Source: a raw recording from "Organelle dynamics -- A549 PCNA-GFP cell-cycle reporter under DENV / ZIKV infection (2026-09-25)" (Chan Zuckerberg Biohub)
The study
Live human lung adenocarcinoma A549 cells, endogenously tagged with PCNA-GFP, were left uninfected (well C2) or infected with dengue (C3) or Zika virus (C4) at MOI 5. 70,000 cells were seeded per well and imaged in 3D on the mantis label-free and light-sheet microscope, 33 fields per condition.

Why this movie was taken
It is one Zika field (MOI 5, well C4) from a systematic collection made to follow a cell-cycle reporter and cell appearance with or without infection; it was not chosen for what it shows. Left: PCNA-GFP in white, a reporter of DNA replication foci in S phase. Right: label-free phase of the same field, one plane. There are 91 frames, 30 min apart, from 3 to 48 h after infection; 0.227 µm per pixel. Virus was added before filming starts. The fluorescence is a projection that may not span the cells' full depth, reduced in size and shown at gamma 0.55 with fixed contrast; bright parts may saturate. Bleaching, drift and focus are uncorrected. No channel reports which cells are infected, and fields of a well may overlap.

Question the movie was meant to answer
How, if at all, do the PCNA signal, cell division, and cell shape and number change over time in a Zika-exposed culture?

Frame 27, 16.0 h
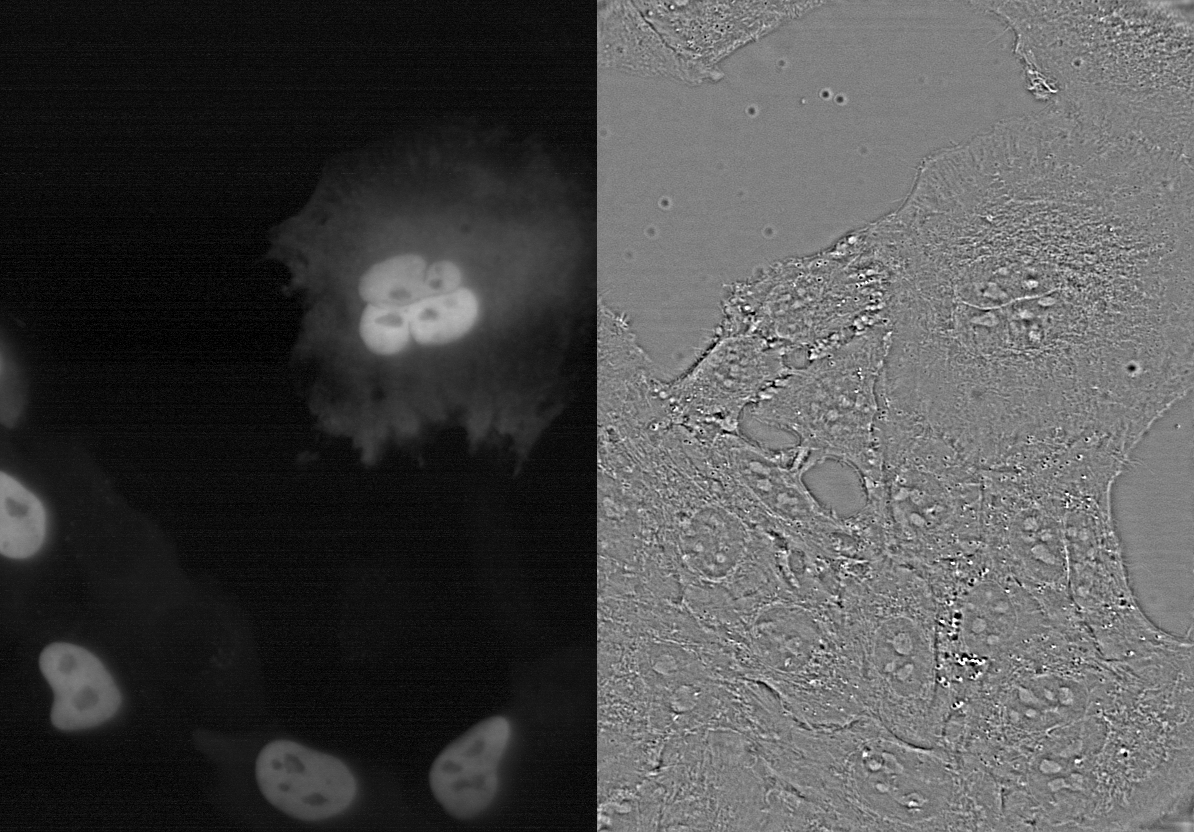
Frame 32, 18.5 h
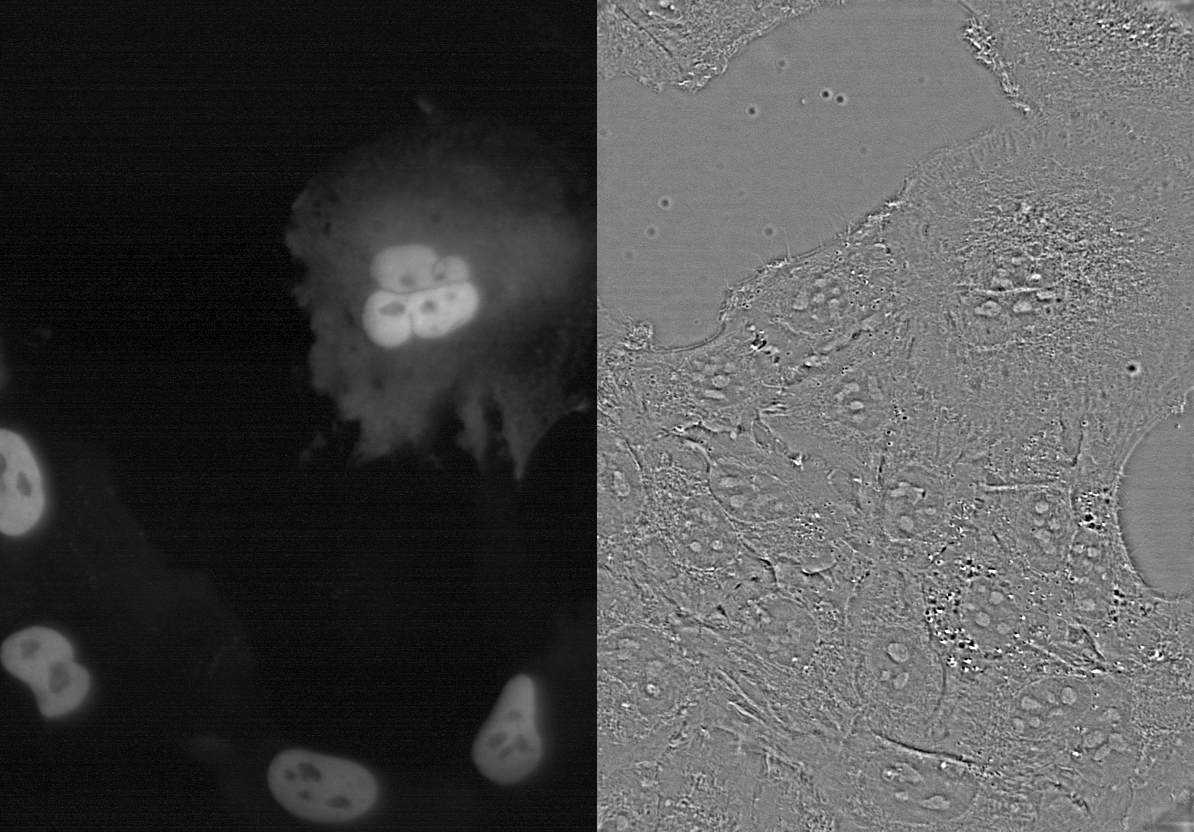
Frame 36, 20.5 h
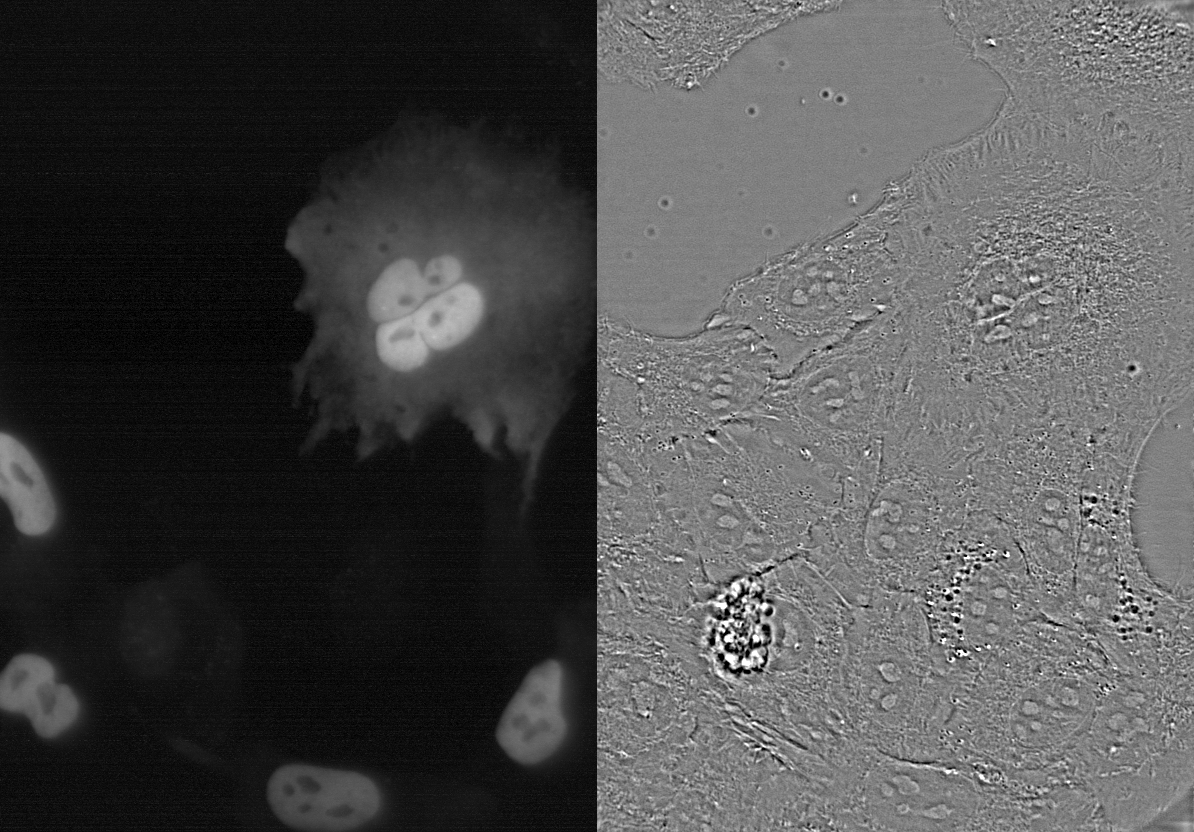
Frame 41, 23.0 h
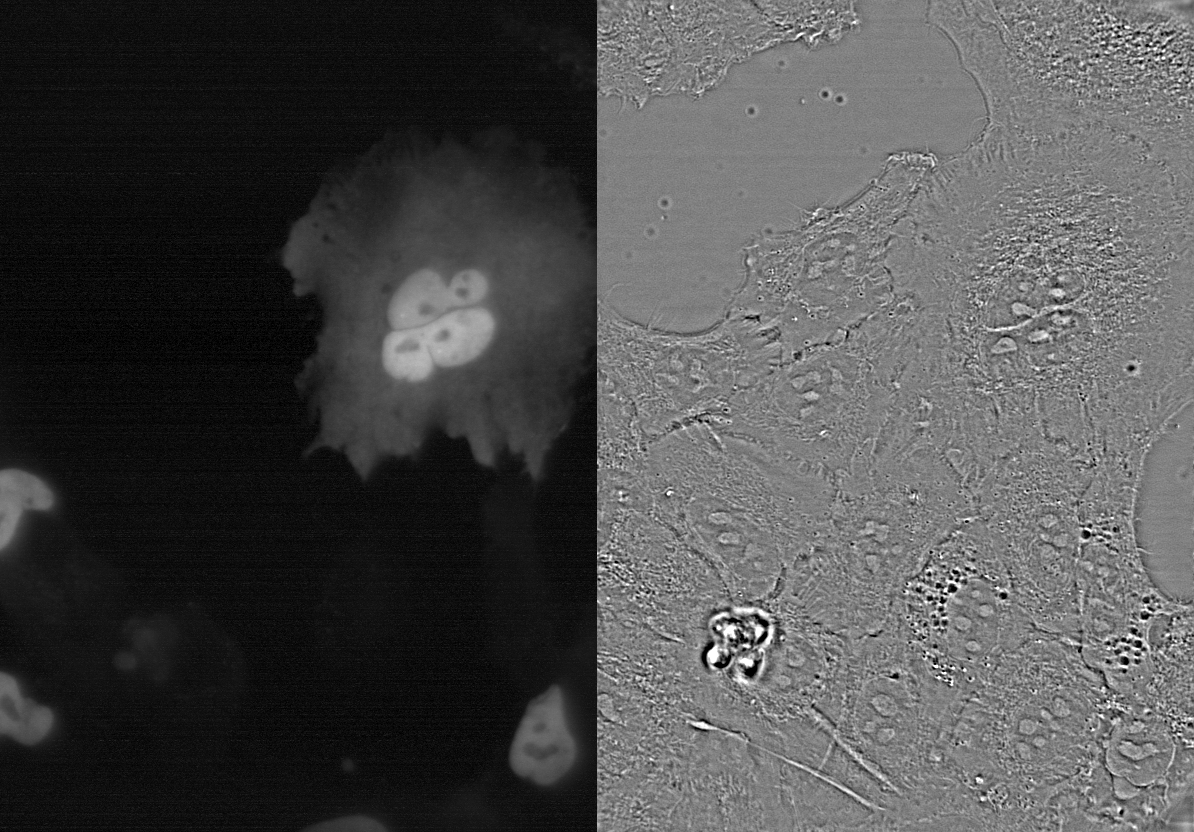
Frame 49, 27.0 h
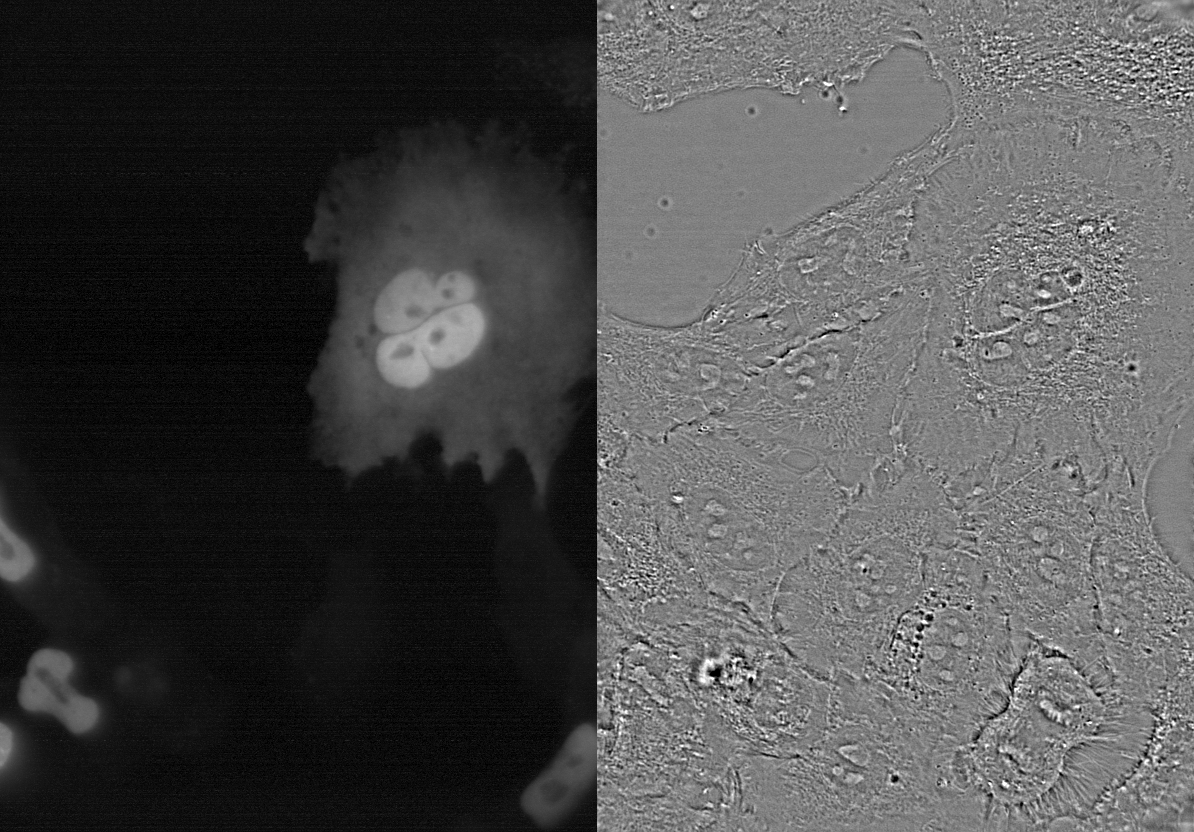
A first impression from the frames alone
Labelled nuclei become indented, hooked or dumbbell-shaped hours before some of these cells die. Seen: smooth oval nuclei at 3-12 h become notched or two-lobed by about 17-20 h. One bends into a hook at 22-24.5 h and another is a dumbbell at 26-28.5 h. The dumbbell cell collapses by 30 h. At 34.5-37.5 h the nucleus at the side border has a bright rim around a darker inside, as if curved around something. The notes blamed mechanical load and treated the deaths separately. Known from other work: orthoflaviviruses build juxtanuclear replication compartments, and infected nuclei can become kidney-shaped around them. Inference: nuclear indentation may be a label-free early sign of infection that precedes death. Crowding, migration or early apoptosis could also deform nuclei, and only a few nuclei are followed.

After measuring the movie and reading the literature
Nuclei bend before some Zika-exposed cells die
In Zika-exposed cultures two cells were seen whose nuclei bent into dumbbell or cup shapes hours before the cells collapsed, which fits a published effect of the virus, but other cells died without such bending and bent nuclei also survived in both Zika and uninfected fields.

What could not be tested comes first: no channel shows infection, no viral antigen is stained, and the link between shape and death was followed in only six cases. The available phase test found no sign of a compartment, and the followed fates argue against a general forecast of death.

The bending itself is real in this projection. In the main Zika field the lower-left PCNA nucleus changes from a shallowly notched oval to a dumbbell. Its solidity is 0.94-0.97 to 16 h, 0.84 at 25 h and 0.74-0.78 at 28.5-29 h, with about a fifth less area; the cell collapses at 30 h. A side nucleus hooks at about 22-25 h but is clipped by the frame edge; a nucleus, probably the same, is still there about 15 h later. A third labelled nucleus stays smooth until shortly before it is lost.

In Zika field 0092 one cup-shaped nucleus stays open towards one side of its cytoplasm for about 14.5 h before collapse. In that field an oval S-phase nucleus dies with at most mild bending, and a binucleate cell bends only just before rounding. Overall 2 of 6 followed collapses had long interphase bending. In 0265 at least four lobed nuclei are intact at 48 h.

In a shuffled census 12 of 20 late scorable objects in Zika fields were clearly deformed, against 4 of 26 in uninfected fields. These are at most about ten and three different nuclei, from one well per condition, eight objects being from one field. Including mild cases it is 15 against 11. Pooled automatic solidity did not separate one control from Zika. This suggests enrichment only.

Specificity is poor. In uninfected 0168, bent and micronucleated nuclei form after divisions and survive, and several lobed Zika nuclei also follow divisions. The main dumbbell cell does not divide in its track, but squeezing in a moving cell beside debris could explain it.

For cupped nuclei the best explanation, inferred, is a viral compartment beside the nucleus. It is already printed: Zika typically distorts the nucleus into a concave bean beside the viroplasm (PMC8699624), and Zika vesicles gather on one side of the nucleus in A549 (PMC13288479). Phase texture in the two main concavities was lower than in the surrounding ring in 20 of 21 measurements; without a positive control this neither shows nor excludes a compartment.

The record has no paper. Left as new is the timing before death, in two cells. The core phenomenon is known.

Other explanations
1. Abnormal or recent mitosis (about 25%; likely for many lobed nuclei). For: lobed or tailed nuclei follow divisions in 0265 (56-91) and 0092 (36-46); in uninfected 0168 kidney, dumbbell and micronucleated nuclei form after divisions at about 64-72 and persist to 91. Against: no division in the dumbbell track.
2. Crowding, migration or stretching (about 25%, about 40% for the dumbbell). For: both main cells move along the sheet; the hooked cell elongates; debris lies beside the dumbbell; its neck is indented from both sides. Against: uninfected fields become crowded with fewer strong deformations.
3. Early apoptosis (about 5%). For: the dumbbell's area is about a fifth lower before collapse. Against: change over hours with sharp rim and nucleoli, then sudden collapse.
4. Projection or clipping (under 5% as full cause). A projection can make a tilted, folded or partly out-of-depth nucleus look hooked or necked, and could explain part of the area loss; frame clipping distorts the side nucleus. Neighbours in the same frames stay oval and controls have the same projection, so it is unlikely to produce the whole course. No averaging or frame skipping applies: all 91 frames were used.

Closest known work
Nearest: PMC8699624 (opened, passage read; Cells 2021): in ZIKV infection the nucleus is 'typically distorted into a concave bean-like shape adjacent to the viroplasm' (Fig. 1, Movie S1 cited); viroplasm more frequent at 24 than 12 h. Same: virus, concave nuclei, time window. Differs: infected cells identified and viroplasm stained; the passage does not time concavity against death. Left as new: only that timing, in two cells.
PMC13288479 (opened, passages; J Virol 2026): A549, Zika and West Nile vesicles cluster on one side of the nucleus. No hit for indentation. Its abstract passage ties asymmetric vesicles to delayed activation of death pathways, which does not favour concavity as a sign of imminent death.
PMC13517270 (opened, passages): compartment beside the nucleus, consistently toroidal only with MR766; strain in this dataset unknown.
PMC10754076 (opened, passages): live imaging of ER clusters converging on the nucleus; no nuclear deformation in passages read.
PMC10766649 (opened, passages): SUN2, cytoskeleton and flavivirus replication; no shape-before-death result in passages read.
PMC9093132 (not opened, abstract opening): Zika and mitotic catastrophe, relevant to rival 1.

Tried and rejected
First segmentation timed out; rerun. Pooled solidity rejected as the test because it merges touching nuclei and includes dead cells and cytoplasm (overlays). It also does not separate conditions: late fraction <0.90 was 0.22, 0.41, 0.47 in Zika, 0.04 and 0.35 in uninfected, 0.16 in dengue. Replaced by a shuffled visual census; condition was hidden but I had already seen most movies, and 17 of the late objects in all Zika and control fields plus 9 dengue ones... were left unscored unevenly: late unscorable 14 Zika, 1 uninfected, 9 dengue, mostly dead or touching nuclei, which could bias the rates. Phase texture, concavity/ring: medians main 1.08, Zika 1.00 and 1.12, uninfected 1.04 and 1.13, dengue 1.07; no infected-specific difference, no positive control, one phase plane, so silent on the compartment. A folder 'other8' that I had not opened was present; viewing it was refused and it was not used.

